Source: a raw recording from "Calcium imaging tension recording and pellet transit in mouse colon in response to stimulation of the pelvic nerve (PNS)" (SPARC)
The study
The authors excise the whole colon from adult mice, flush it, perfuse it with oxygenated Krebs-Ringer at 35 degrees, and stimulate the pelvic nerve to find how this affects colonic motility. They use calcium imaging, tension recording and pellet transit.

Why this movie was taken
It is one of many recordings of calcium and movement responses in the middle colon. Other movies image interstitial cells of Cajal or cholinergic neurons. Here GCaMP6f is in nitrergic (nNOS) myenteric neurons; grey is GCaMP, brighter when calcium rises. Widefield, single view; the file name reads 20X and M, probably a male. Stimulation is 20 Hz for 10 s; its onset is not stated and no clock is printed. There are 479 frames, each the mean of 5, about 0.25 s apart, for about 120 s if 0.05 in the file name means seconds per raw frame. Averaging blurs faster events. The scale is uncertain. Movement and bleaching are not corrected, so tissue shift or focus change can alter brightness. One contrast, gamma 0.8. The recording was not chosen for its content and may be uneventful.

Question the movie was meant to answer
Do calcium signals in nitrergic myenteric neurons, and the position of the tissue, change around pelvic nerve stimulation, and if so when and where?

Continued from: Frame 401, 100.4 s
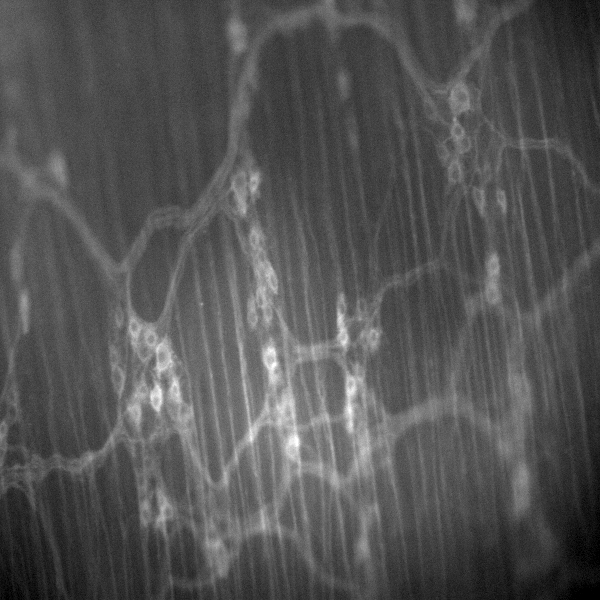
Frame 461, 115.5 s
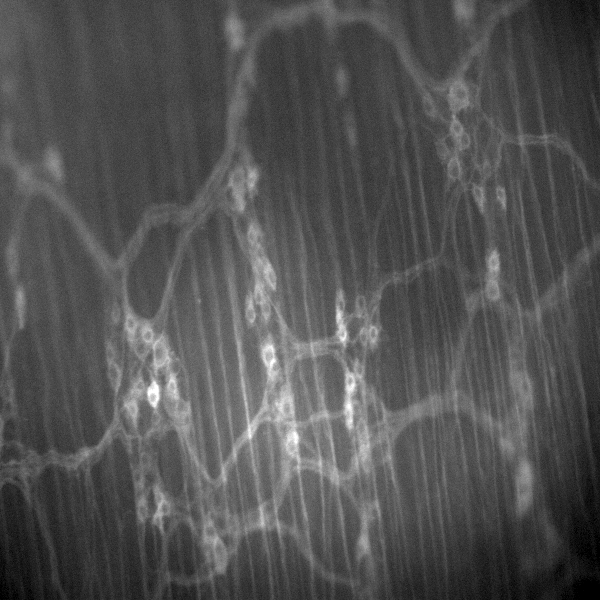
One nitrergic neuron very probably gains calcium while the muscle only rocks the wall gently. The plexus continues small to-and-fro movements along the presumed long axis every few seconds, away from the left-ganglion side by 105 s, back and forth again by 109 s, toward that side near 114 s and partway back by 115.5 s. Ganglion spacing stays within about 2%, so the segment is mostly transported, probably by weak intermittent contraction elsewhere. As the wall tilts, lower and right neurons sharpen while the upper-left cluster softens; the low central neuron again becomes a ring, so its filling at 100.4 s was mainly defocus.

The lower left-ganglion neuron turns solid between about 100.4 and 102.2 s, reaching roughly 1.5 times its brightness at rest, and stays there through 115.5 s apart from a slight dip at 112–114 s. Ringed neighbours around it do not change, and the wall is slow and in focus, so defocus and illumination are unlikely causes. Sustained firing would do this; the dip coincides with movement, and saturation hides the true size. Its neighbours do not join in, so this looks like the activity of a single cell rather than recruitment of the network.

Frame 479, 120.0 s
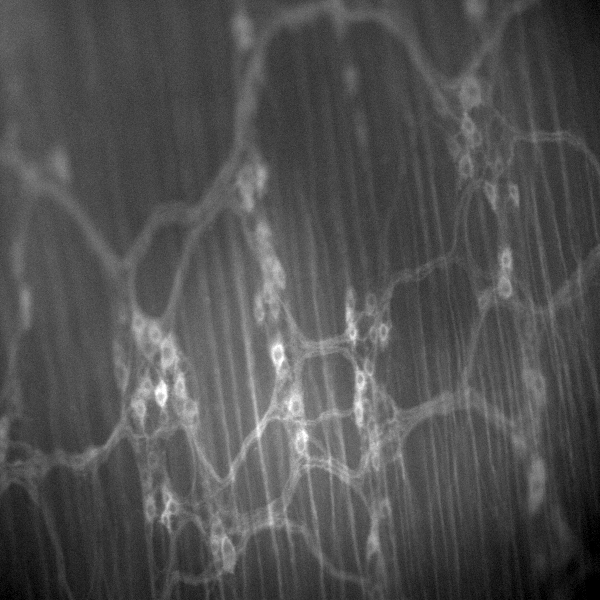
The muscle gives the wall one more gentle rock, and the single active neuron stays bright. The nitrergic plexus slides away from the left-ganglion side along the presumed long axis, slows to a turn around 117.7–118.5 s, then comes about halfway back by 120.0 s. Right ganglia end slightly farther along than left ones, widening their spacing by only 1–2%. The segment is again mostly transported, probably by weak force from elsewhere.

As the wall returns, it shifts in depth: low central neurons regain rings and the strands beside them split into separate axon bundles, while upper left-ganglion neurons soften. The lower left-ganglion neuron stays solid to 119.2 s, then dims slightly and shows a hint of its nucleus at 120.0 s. The whole field softens at the same moment, and this neuron is still about 1.4 times brighter than at rest compared with its neighbours, so its calcium has probably not fallen far.

Over the movie, the clearest shared calcium rise was in a minority of nitrergic neurons from about 38 to 50 s, alongside the largest wall movements. Without a marked stimulus onset, it fits pelvic recruitment of a subset but cannot by itself be assigned to the nerve.

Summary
Nitrergic neurons sit in ganglia between the colon's muscle layers; in the colon generally, many relax muscle through nitric oxide, so pelvic drive might excite them. The plexus slid from the start, reversed at 9.8 s, reached a limit near 15 s and returned by 26.1 s. After a rest at 30.1–33.4 s it was swept back and forth, with its fastest run at about 37–39.5 s crossing over a third of the view. From about 43 s it was also carried along the motor fibres, by nearly a third of the view at 59 s, and did not return until about 80 s. Long-axis ganglion spacing changed by 10% or more near 18, 39 and 65 s, so local stretch or shortening accompanied the transport. Movement was gentler after 100 s, and the plexus ended displaced.

Calcium probably rose in a minority of nitrergic neurons during these sweeps. About a third of the neurons sampled, spread over several ganglia, became 1.4–2.3 times brighter at about 39–47 s, while neighbours in the same light and focus did not. The extra brightness faded at different rates, in some by 50 s and in the slowest by 72 s. A smaller rise in some of the same neurons occurred near 6 s, and one left-ganglion neuron brightened alone from about 101 s. Tilt, focus and uneven light explain most other changes.

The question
Largely yes, except for the cause. The tissue changed position repeatedly along both axes: compare 0.0, 26.1, 39.2, 59, 67 and 120.0 s. Calcium very probably rose in a subset of neurons in the left ganglion, beside the central ganglion, at the upper-left strand junction and in the upper-right ganglion; it is clearest in the sharp frames at 42.4–43.5 s. Its onset, around 36–39 s, is hidden by motion smear, and saturation hides its size. It was not network-wide. The movie does not mark stimulus onset. However, five other recordings with the same stimulus settings also show movement first surging at about 28–40 s, which favours an evoked response here beginning near 33.5 s. A spontaneous motor complex is not excluded by this movie alone.

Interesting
First, neighbouring nitrergic neurons behaved differently: some stayed bright for ten seconds or more while others beside them did not change. In spontaneous motor complexes, some nitrergic neurons fire sustained trains and are thought to be interneurons, while others fall quiet and are thought to be inhibitory motor neurons (PMC4639702). Pelvic drive may recruit the same division. Confidence is moderate for the split, low for cell identity. Later staining of the imaged neurons, with nicotinic block during stimulation, would test it.

Second, stretch alone is an unlikely trigger. Left-ganglion neurons brightened as the gap beside them widened by about 15% at 39 s, but a similar stretch between central and upper-right ganglia at 65–66 s came while calcium in the responding neurons there was falling. Confidence is low, because tilt can mimic stretch and adaptation is possible; controlled stretch without nerve stimulation would separate them.

Third, movement along the two axes had different timing: long-axis motion stalled near 36.7 s while motion along the fibres continued, the fibre-axis drift lasted through several long-axis swings at 43–59 s, and the return near 70 s began along the fibres. Longitudinal and circular muscle may be driven separately. The motion is certain, the cause speculative. Two-axis tension recording, with and without tetrodotoxin or atropine, would test it.

